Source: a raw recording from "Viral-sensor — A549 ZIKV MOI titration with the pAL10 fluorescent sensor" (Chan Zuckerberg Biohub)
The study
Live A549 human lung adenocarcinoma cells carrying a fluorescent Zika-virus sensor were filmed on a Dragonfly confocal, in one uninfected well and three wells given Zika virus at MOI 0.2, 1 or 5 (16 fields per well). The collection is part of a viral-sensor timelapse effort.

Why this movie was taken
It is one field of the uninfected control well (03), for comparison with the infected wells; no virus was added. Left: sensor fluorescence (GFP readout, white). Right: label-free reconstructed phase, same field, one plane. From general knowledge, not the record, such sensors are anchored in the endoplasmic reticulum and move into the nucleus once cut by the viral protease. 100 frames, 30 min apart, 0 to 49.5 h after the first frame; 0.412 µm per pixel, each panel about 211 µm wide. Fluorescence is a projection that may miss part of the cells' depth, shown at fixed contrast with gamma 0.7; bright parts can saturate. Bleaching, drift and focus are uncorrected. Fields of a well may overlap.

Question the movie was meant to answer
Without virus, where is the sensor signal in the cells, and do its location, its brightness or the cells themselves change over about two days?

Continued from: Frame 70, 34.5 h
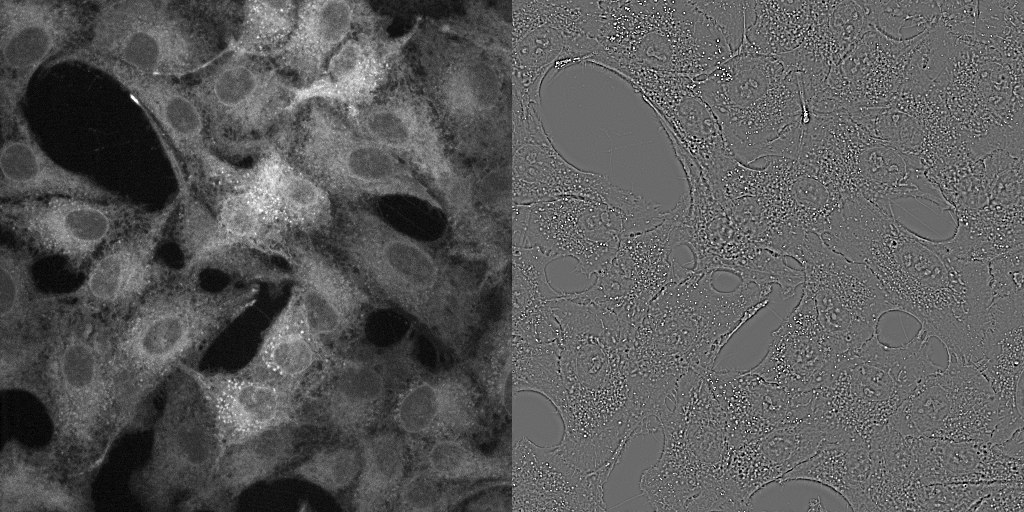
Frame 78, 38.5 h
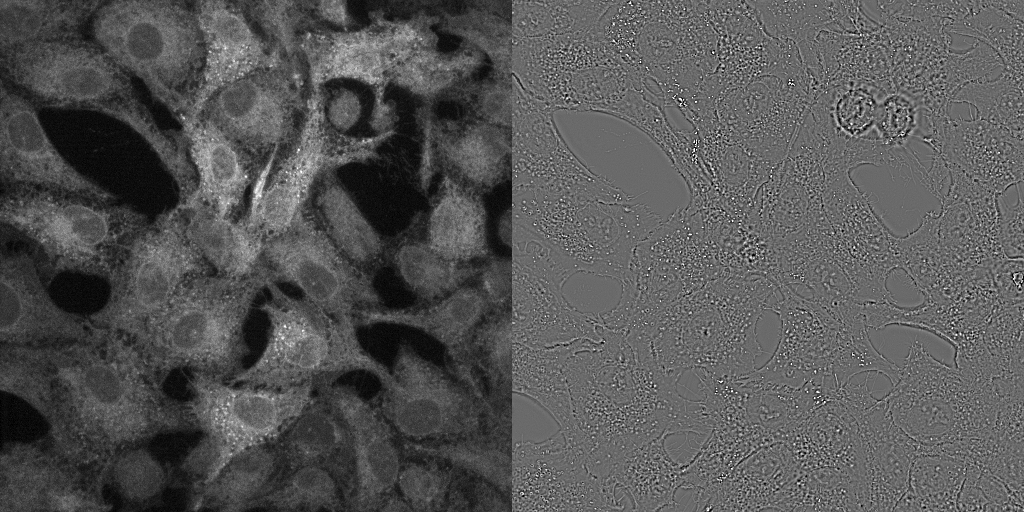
Two neighbouring cells on either side of the right-hand oval gap divide in turn, and their rounding pulls the sheet open between them. The lower one's nuclear rim fades by 36.5 h. At 37.0 h its margin draws in and the sensor surrounds a dark ring with a brighter centre, probably condensed chromosomes in prometaphase that exclude ER. It is already two bodies at 37.5 h, and the daughters are spreading by 38.5 h. The upper cell has a rimmed nucleus at 37.0 h, has contracted by 38.0 h and is two round bodies in phase at 38.5 h, where the sensor again captures only part of the tall cells. Neither pair's nuclei can yet be judged securely. The space they vacated stays bare, crossed by taut processes of neighbours. Another pair divides near the bottom at 38.0 h.

The two abutting bright cells separate by 36.5 h. The left nucleus is rimmed then, while the right one is hidden in thick cytoplasm until a rim reappears from 37.0 h; separation removes the overlap that confused them. A bright upper cell stretches a tail down to them, then moves right, leaving bright strands. Elsewhere, including the puncta-rich daughters, flat nuclei remain darker than their cytoplasm.

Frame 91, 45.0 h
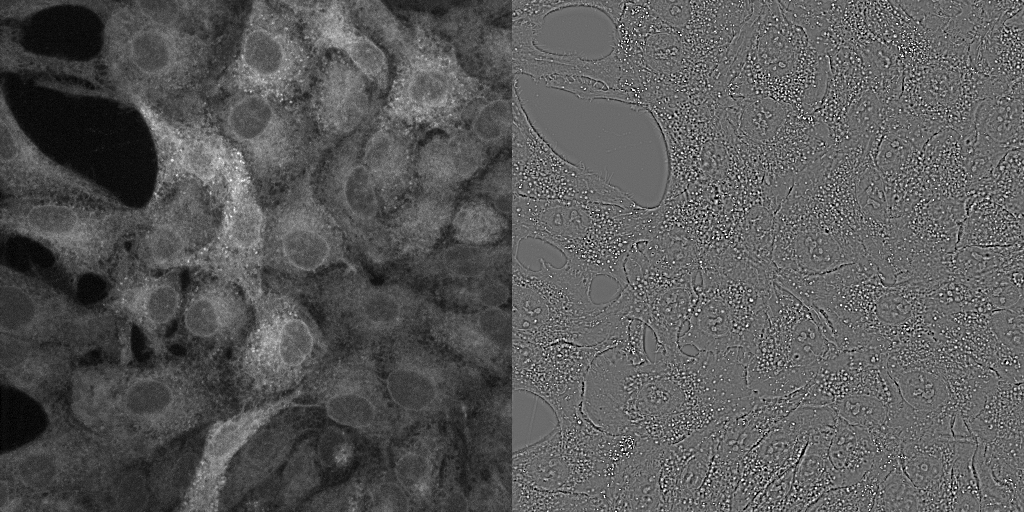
The sheet closes over much of its bare space while dividing, and the sensor stays with the ER. The upper right pair is flattening by 39.0 h, and by 40.5 h at least one daughter shows a clear rimmed, darker nucleus. Above it, another granule-rich cell has rounded by 39.0 h, and a round body there at 39.5 h flattens by 40.5 h; two adjoining bright cells with rimmed nuclei at 42.0 h are probably sisters. The oval gap shrinks and is gone by 42.0 h.

A central cell gives a clearer test. It is flat at 42.0 h, but by 43.0 h it is cleaving in two beside vacated substrate crossed by retraction fibres. By 44.5 h its two daughters have rimmed, darker nuclei, and by 45.0 h they fill most of that space. A cell on the right divides at nearly the same time. At the bottom, a dim cell with scattered puncta is two bodies at 41.0 h; from 42.0 h one daughter keeps a compact bright cluster beside a dim nucleus, probably gathered lysosomes or other vesicles and not nuclear sensor.

The bright cell with the long tail has retracted it by 41.0 h, then joins its bright neighbour in an arc around dimmer cells. One puncta-rich daughter narrows into a spindle and heads out of the field. The large left gap persists, so coverage is still incomplete.

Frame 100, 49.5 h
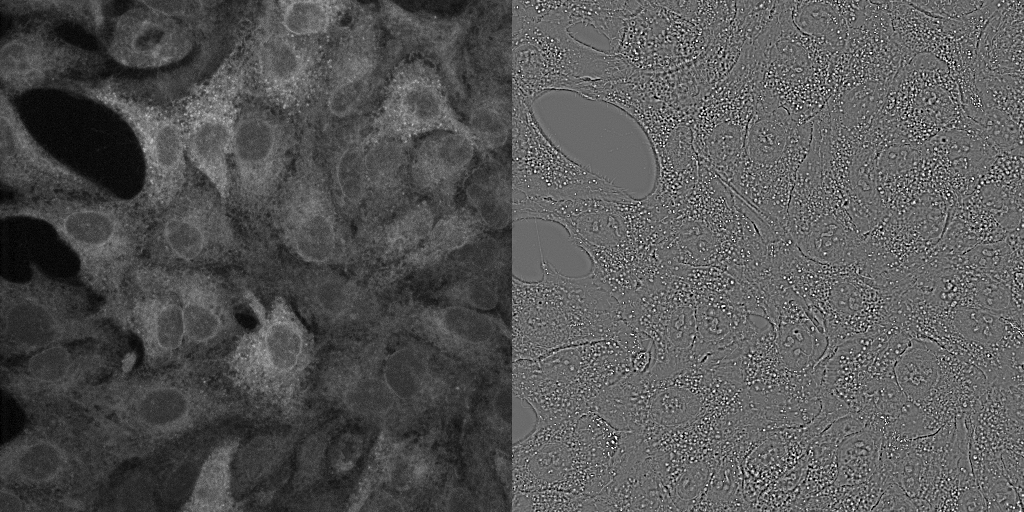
The uninfected sheet keeps rearranging and dividing to the end, with the sensor still in the ER. The lower of the two arc-forming bright cells stretches a tail to the bright cell below by 47.0 h, then pulls it in and thickens by 48.0 h, while a small hole opens at the former contact. Its nucleus looks as bright as the cytoplasm near 46.5 h but is rimmed and darker by 49.0 h, again favouring thickness over cleavage.

Cells fill most of the upper left gap, yet another gap widens below the large one, so the sheet is still not sealed. Beside the upper gap, a cell flat at 49.0 h has drawn in its margin by 49.5 h, its ER surrounding a dark ring with a brighter centre, probably prometaphase chromosomes.

Over two days, brightness follows cell shape and expression differences, although bleaching is uncorrected. Division, migration and crowding caused no sustained nuclear accumulation in readable cells; brief shifts or nuclei hidden in tall cells cannot be excluded.

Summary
Uninfected A549 cells keep this sensor in a cytoplasmic mesh and a rim around the nucleus, as expected of a protein anchored in the ER and its continuous nuclear envelope. From sparse islands covering about 20% of the field at 0 h, the cells crawl, divide and probably also enter from outside, covering about 94% by 49.5 h. Protrusions form and withdraw, tails detach and contacts break, so gaps reopen repeatedly, notably at 23–29 h and 33–38.5 h. Divisions recur from about 4.5 h, and a probable prometaphase cell at 49.5 h shows that proliferation continues in the crowded sheet.

During mitosis the cells round up and the sensor surrounds dark, probably chromosomal regions. In cells followed through cleavage at 7.5, 31.5, 32.5 and 43.0 h, it returned to rimmed, darker nuclei about 1 to 1.5 h later. Bright, compact cells sometimes hid their nuclei, but spreading usually revealed an intact rim (25.0, 28.5, 49.0 h), which favours thick cytoplasm over sensor cleavage.

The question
The movie answers clearly for location in flat cells and partly for the rest. Without virus, the sensor stays mainly cytoplasmic with a nuclear rim: in sampled flat nuclei, the nuclear signal was about 0.65–0.75 of the surrounding cytoplasm at 0 h and 0.7–0.9 at 49.5 h. In one MOI 5 field of the same dataset, three strongly switched nuclei at 19.5 h measured 3.6–5.0, an obvious change that no readable nucleus here resembles. I saw no sustained nuclear accumulation through division, migration or crowding. Brightness varies among cells and with their shape. Typical cell signal fluctuates without a steady trend until late, then ends lower, and the brightest cytoplasm falls by about a third from the start; bleaching, focus, spreading and lower expression cannot be separated. The cells themselves change greatly, from islands to a dense sheet. Tall or overlapping cells, brief shifts between frames and low levels of free GFP remain unresolved, and one field cannot represent the whole well.

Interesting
First, retraction fibres and left-behind strands carry faint signal (6.5, 19.5 h), although ER is usually scarce in such thin structures. Some sensor may reach the plasma membrane or be free in the cytosol, or strands may hold migrasomes, which are known to carry cellular contents (PMC9023195); autofluorescence is possible. Confidence is low to moderate. Membrane and ER markers, with sensor-free cells, would test this.

Second, bright puncta persist in one cell and appear in both its daughters (24.5–34.5 h). In another division, scattered puncta at 40.0 h precede a compact cluster beside one daughter's nucleus from 42.0 to 49.5 h. I am confident of the puncta, but their identity is a guess: lysosomes receiving sensor by ER-phagy, aggregates, or autofluorescent granules. LysoTracker, an acid-stable tag, autophagy inhibition and sensor-free cells could separate these.

Third, mitotic rounding seems to reshape the young sheet. A contact is lost as its partner contracts into division (18.5–19.0 h), and bare space widens beside dividing cells at 37.0–38.5 h and 42.5–43.5 h, then closes as daughters spread. Confidence is moderate, because migration also breaks contacts. Comparing gap opening with and without mitotic arrest, beside a junction marker, would test it.

